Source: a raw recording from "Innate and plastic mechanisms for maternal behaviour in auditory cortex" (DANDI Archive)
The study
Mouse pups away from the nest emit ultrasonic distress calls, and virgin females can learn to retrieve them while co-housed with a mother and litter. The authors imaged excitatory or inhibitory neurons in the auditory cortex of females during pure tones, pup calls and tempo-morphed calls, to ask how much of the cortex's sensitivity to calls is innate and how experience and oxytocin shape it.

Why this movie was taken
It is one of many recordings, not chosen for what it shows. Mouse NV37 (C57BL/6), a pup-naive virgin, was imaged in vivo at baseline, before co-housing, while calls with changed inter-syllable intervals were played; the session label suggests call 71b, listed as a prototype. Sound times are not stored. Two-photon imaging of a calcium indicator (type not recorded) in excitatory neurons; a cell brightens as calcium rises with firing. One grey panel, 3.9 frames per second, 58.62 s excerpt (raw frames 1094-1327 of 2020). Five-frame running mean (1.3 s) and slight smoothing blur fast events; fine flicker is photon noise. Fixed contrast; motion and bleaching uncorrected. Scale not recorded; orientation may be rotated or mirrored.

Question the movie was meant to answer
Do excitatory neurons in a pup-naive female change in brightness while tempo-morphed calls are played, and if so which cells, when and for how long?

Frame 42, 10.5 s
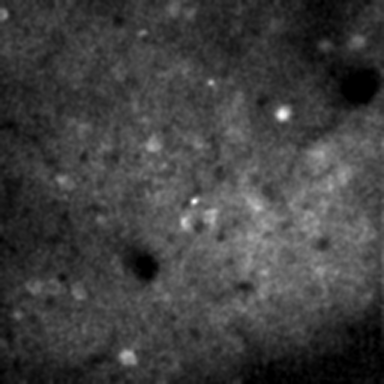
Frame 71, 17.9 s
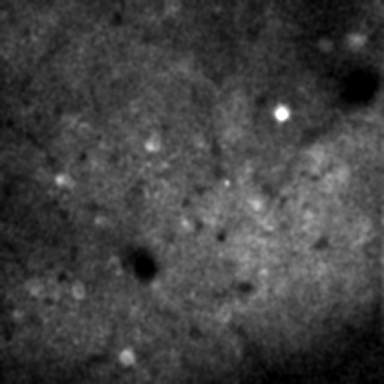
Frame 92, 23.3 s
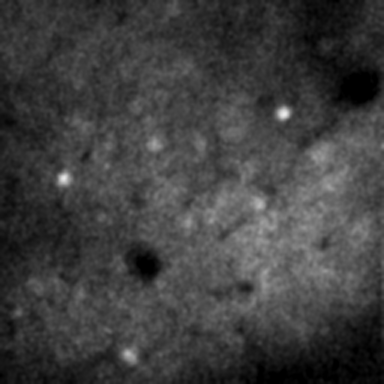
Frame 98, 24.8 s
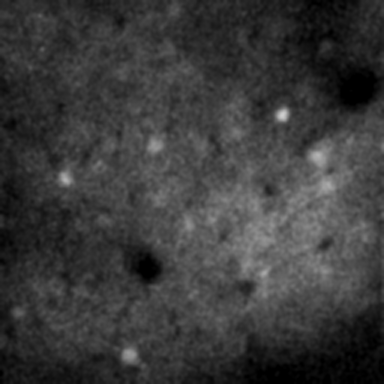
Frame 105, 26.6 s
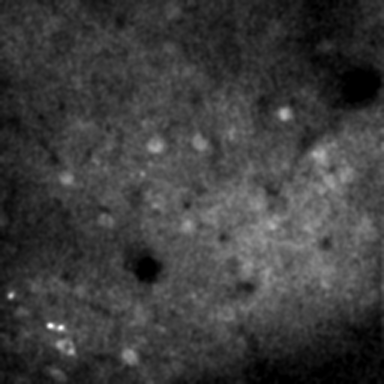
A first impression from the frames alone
The 'slanted structure' that flares at about 8 s lies at the site of the neuropil-edge neuron that bursts 33 s later, so this cell may be a third repeat burster. Seen: the streak at 8.2 s lies, as closely as the sheets allow, at the same site as the soma that clips at 41.7 s. The site is also brighter than usual at 20.0 s, when the isolated cell rises, and again near 51.7 s. The notes treated the 8 s flare as an unidentified neurite or grazed soma and counted one burst for this cell. The shape differs between events: one oblique streak at 8 s, a soma with several radiating processes at 41.7 s. Inference: either one neuron fired twice and the plane cut it differently, or the first event was confined to one dendrite or to a neurite of another cell crossing this soma. A branch event without a full somatic burst would be the more unusual reading. The clipped peak and the 1.3 s averaging prevent a choice.

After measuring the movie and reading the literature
One apparent burst is probably two overlapping structures
A bright streak that looks like a neuron's first burst is probably a separate thin structure lying across that neuron, because the streak and the neuron brighten at different times, although a branch of the same neuron cannot be excluded.

The tests that would settle this, a z-stack and the full 2020-frame traces, could not be run; what follows concerns one neuron in one field of one mouse.

Neurons expressing a calcium indicator fill cortex with glowing dendrites and axons, so one spot in a two-photon image can hold more than one cell. The first reader saw a slanted streak at 8 s where a neuron with radiating processes burst at 41 s, and asked whether it fired twice.

The place is right, but the shape is displaced. The streak is a bent band along the soma's upper-left border, ending outside it, its centre about 4 px away. Its tail rises by 315 units at 8 s and 67 at 42 s; the soma's far edge rises by 19 and 315. A factorisation given no templates finds the same two shapes in this movie. The 20 s brightening is the streak, and those at 51 and 54 s are the soma. The neuron thus does brighten repeatedly, but 8 s should not be counted as its burst.

Across three recordings, 8 of 8 soma brightenings begin without the streak, and 6 of 6 streak increments come without a clear soma increment; one of the six defines the template. Evidence outside the main movie is weaker: templates come from here, factorisation does not separate the two there, and all four streak increments lie near soma activity.

Could the image have been made by the processing? Residual motion is at most 0.4 px, too little for the offset. The five-frame mean blurs time and both main events are clipped, but neither moves a source sideways. Excerpting matters: few events are available. A single optical section is itself the likely origin of the overlap. A moving plane is a real concern, since the surroundings differ at the strong bursts (r 0.60-0.77). However, the streak events at 8 and 20 s and the soma events at 51 and 54 s share surroundings as similar as the two streak events do (0.77-0.87 against 0.80-0.87).

I infer, without proof, that the streak is another cell's process or grazed soma. A proximal branch should light in the four strong bursts that light other processes; calcium failure is known in higher-order L2/3 branches (PMC8979587). A branch event stays possible, because the streak touches the soma and four of six streak events follow or accompany soma activity, which is not beyond chance (p = 0.19).

That crossing processes produce false transients, recognised by the wrong shape, is established (PMC8815790). The source paper could not be opened. The finding is a caution about counting bursts and says nothing about calls.

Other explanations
(1) Branch-confined event of this neuron: about 0.15. For: the streak touches the soma; 4 of 6 events fall near soma activity; in 15980958 the streak trace follows the soma trace by about 5-8 s (r about 0.5); L2/3 branches with failed back-propagated calcium exist (PMC8979587). Against: those branches are higher-order; the streak stays dark at the onset of 4 of 4 strong bursts.
(2) Same neuron cut differently by a moving plane: about 0.12. For: surroundings differ at the strong soma bursts: 8 s against 42 s r 0.77; 15980958 42.6 s against its streak events 0.61-0.68; 15980959 31 s against 45.6 s 0.69. So the 15980958 sequence does NOT exclude it. Against: the plane match of 8 and 20 s with 51 and 54 s; in 15980959 at 57 and 57.6 s (surround r 0.93) the soma rose first and a streak-like increment followed.
(3) Motion, averaging, clipping or noise: about 0.03. Residual shifts are at most 0.4 px. A soma image shifted 4 px and blurred reaches r 0.83 with the streak, so overall shape alone is weak evidence, but no such shift occurred.
(4) Another cell coupled to this one: contained in the best explanation, untested.

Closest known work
PMC8815790 (opened, passages): nearest. Its Figure 1 caption shows transients in a neuron's mask that come from a dendrite or a neighbour, recognised because the spatial profile does not match the neuron. Same: shape mismatch exposes a false transient. Differs: a method paper. Left as new: only this one instance, followed across three recordings of one mouse.
PMC5823956 FISSA (abstract only): contamination of ROIs by neuropil and other cells.
PMC8979587 (opened, passages): L2/3 branches where back-propagated spikes give little calcium; supports the branch rival, but by direct electrical control and in higher-order branches.
PMC6974354 (opened, passages): in L5 cells nearly all tuft events are seen in the soma, about 40% of somatic events attenuate toward the tuft; other layer, area and compartment.

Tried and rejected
WITHDRAWN from the first draft: that the quick succession in 15980958 rules out a plane change; the plane there does differ (surround r 0.61-0.68).
WENT AGAINST OR WEAK: NMF did not separate soma and streak cleanly in the other two movies, so repeats there rest on main-movie templates. In 15980958, 51 s against a local baseline matches the streak only at r 0.40 (soma 0.09; bootstrap interval of the difference 0.11-0.50). In 15980959, total images at 45.6 and 57.6 s look mostly like the soma (r 0.89 and 0.94 to the 42 s soma; tail/soma ratio 0.49 and 0.33); only the increments look like the streak. Shape constancy failed in some control windows (r as low as 0.04, with weak events or neighbours); clear repeat bursters held 0.84-0.99.
NOT SIGNIFICANT: soma bump at 22.5 s (0.13, null sd 0.27) and at 46.6 s in 15980958 (0.11, 0.10). Streak and soma traces: no positive correlation at zero lag in any of 3 movies (-0.21, -0.15, -0.08).
NO PARENT CELL found: the best distant spot (272, 153), r 0.87, rests on one or two events. The thin arc near the streak at 8 s was not pursued.

